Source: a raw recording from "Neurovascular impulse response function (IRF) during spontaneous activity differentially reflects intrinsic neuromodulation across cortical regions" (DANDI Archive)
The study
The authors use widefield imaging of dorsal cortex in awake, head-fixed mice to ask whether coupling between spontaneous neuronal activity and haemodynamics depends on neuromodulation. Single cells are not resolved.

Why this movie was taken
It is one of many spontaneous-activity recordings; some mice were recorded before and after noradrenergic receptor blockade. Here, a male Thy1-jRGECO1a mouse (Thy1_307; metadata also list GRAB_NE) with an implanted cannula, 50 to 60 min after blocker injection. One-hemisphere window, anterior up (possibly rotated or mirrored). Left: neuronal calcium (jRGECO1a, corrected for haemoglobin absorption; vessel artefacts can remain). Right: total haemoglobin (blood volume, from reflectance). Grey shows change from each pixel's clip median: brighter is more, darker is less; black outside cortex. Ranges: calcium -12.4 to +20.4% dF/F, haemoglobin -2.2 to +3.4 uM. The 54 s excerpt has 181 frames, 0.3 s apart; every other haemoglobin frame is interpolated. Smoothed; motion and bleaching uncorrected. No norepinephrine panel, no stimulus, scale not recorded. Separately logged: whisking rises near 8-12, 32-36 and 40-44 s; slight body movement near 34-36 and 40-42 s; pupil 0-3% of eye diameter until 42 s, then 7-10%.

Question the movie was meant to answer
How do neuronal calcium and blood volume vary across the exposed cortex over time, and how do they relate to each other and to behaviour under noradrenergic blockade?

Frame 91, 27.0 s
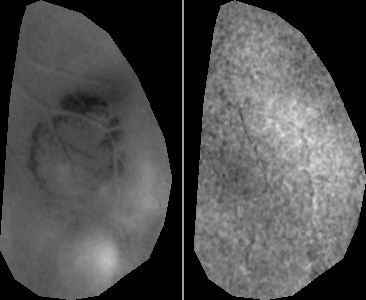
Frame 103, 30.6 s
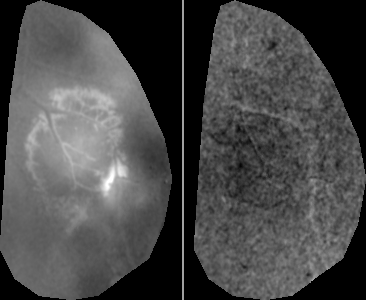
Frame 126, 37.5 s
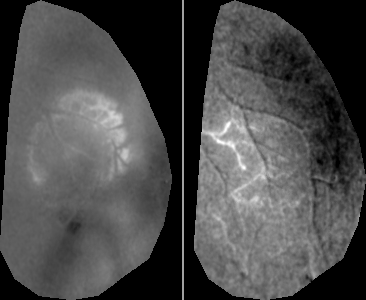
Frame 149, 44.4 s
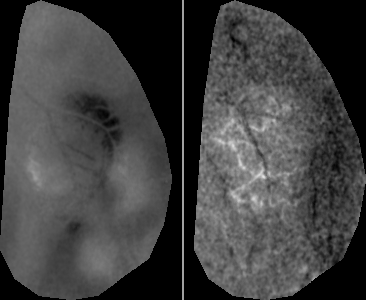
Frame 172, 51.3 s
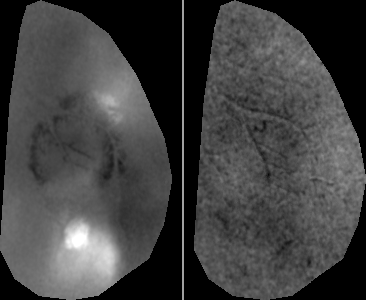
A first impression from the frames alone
An anteromedial vessel abruptly loses blood in both body-movement bouts but not in the whisking-only bout. Seen: the branch turns sharply dark at about 34.2 s (already partly in interpolated frame 114) and is dark again by 43.2-44.7 s, recovering over seconds. Nearby tissue stays closer to its median and medial arterioles fill. It is not dark at 9.0-11.4 s, when whisking was logged without body movement. The earlier measurement was losses of about 1.6 and 2 uM within 0.6 s. Established: dural vessels can constrict, and large veins can lose blood early, with movement. Inference: a dural artery, or a vein squeezed by pressure or brain displacement, may respond to body movement rather than whisking. Because it persists under noradrenergic blockade, it may not need those receptors, if the vessel was reached by the drug.

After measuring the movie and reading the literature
Front brain-surface vessel suddenly loses blood during fidgets
In one mouse given noradrenaline-receptor blockers, one small branching vessel at the front of the brain window quickly lost blood in four of seven brief fidgets and refilled over seconds, resembling the early blood loss already reported in draining and brain-membrane veins when mice start to run.

Two limits come first. The proposed contrast, body movement but not whisking, did not survive; and the tests that would name the vessel or its cause (depth, angiography, pressure, behaviour at full rate, drug access) cannot be run on these clips.

What is seen is one small branching vessel, in one mouse. It falls 1.6 uM by 34.2 s and 2.3 uM by 42.6 s, each within one real 0.6 s sample, and recovers over 4-5 s; nearby tissue falls about half as much. Median-independent steps of -0.66 and -1.26 uM exceed anything at displaced positions (-0.39). The mask was drawn from these frames, so main-clip sizes are somewhat inflated. In a later blockade recording, an out-of-sample test, it falls again at 13.2 s (-0.79), and slowly and marginally near 47 s (-0.43 to -0.48 against -0.41). That makes 4 drops in 7 testable bouts, and no other step beyond the displaced minimum in these two clips.

Could processing make this? Frame interpolation did not, since odd frames are real. Clip-median subtraction did not, given the step test. In-plane motion contributes at 34.2 s, but the vessel stays dark in a nearly motion-free frame at 34.8 s, and equal motion elsewhere gives no drop. Removing whole-field components keeps the sharp falls but shortens the tail. The calcium panel shows the inverse residual, supportive though haemoglobin-corrected. Out-of-plane movement remains possible, and behaviour averaged over 2 s hides onset order.

The trigger is undecided. Body-defined bouts gave 4 drops of 6, whisking-defined bouts 4 of 6, and every drop had both.

Identity is undecided too. The vessel behaves opposite to arterioles, reaching its minimum before their peak in 4 of 4 drops, but they have already begun to rise. It resembled veins with masks chosen by its own time course (0.63 in the other recording), yet an independent vein seed correlated only 0.55 and 0.24 and lagged it in 4 of 4. I narrowly prefer passive emptying of a superficial vein (45%) over active dural constriction (35%); both are inference.

The baseline recording is inconclusive. I first read it as a weak response, but that template was misplaced by several pixels; realigned, falls reach -0.60 against a displaced minimum of -0.55, with motion. No comparison with blockade is justified.

The nearest work opened, PMC11931294, already reports fast early haemoglobin loss in draining and meningeal veins at locomotion onset; PMC4181491 reports dural constriction. New here is only an instance during small fidgets under noradrenergic blockade. The source paper was not found; its record does not mention it.

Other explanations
1. Active dural (artery or vein) constriction, about 35%. For: most dural vessels constrict with locomotion and some do not respond; this vessel leads the pial vein seed in 4 of 4 drops. Against: loss within 0.6 s seems quick for muscle (inference).
2. Brain displacement, tilt or focal shift changing apparent absorption, about 17%. For: edge motion at 34.2 s and around 47 s; shorter tail after component removal. Against: dark motion-free frames, single-signed trough, equal motion without a drop. Out-of-plane movement was not tested.
3. Processing artefact, about 3%. Against: real frames, vessel-shaped, a second recording.
Trigger: body movement, whisking and arousal cannot be separated (4/6 against 4/6). Large calcium events at 6.6 and 24.9-25.2 s had no drop, so cortical activity alone does not suffice.

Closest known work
Nearest, opened: PMC11931294, widefield total haemoglobin in awake mice. Fast early fall in large draining veins and a larger one in meningeal veins at locomotion onset, not scaling with locomotion size; compression by intracranial pressure suggested, not measured. Same: technique, sign, speed, trough before arterial peak. Differs: locomotion not small fidgets, thousands of events, no adrenergic blockade, identified vessel classes.
PMC4181491 (opened): two-photon; dural vessels mostly constrict with locomotion (29 vessels), 8 did not respond, 3 dilated; pial vessels dilate.
PMC8802326 (opened in passages): intracranial pressure rises before locomotion; fidgets drive haemodynamics.
PMC4764666 (Gao and Drew 2016): could not be opened.
Left as new: only that such a fall was seen in one vessel of one mouse during small fidgets under noradrenergic blockade.

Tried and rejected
Rejected: interpolation; in-plane motion as the whole cause; a generic local fluctuation; cortical activation alone. Rejected: body movement favoured over whisking (4/6 each). Rejected after recheck: weak baseline response (template misplaced), and strong independent vein covariation. Uninformative: sharp-drop search in the other mouse, dominated by vein-edge motion. Two searches found no report of such drops under adrenergic blockade.

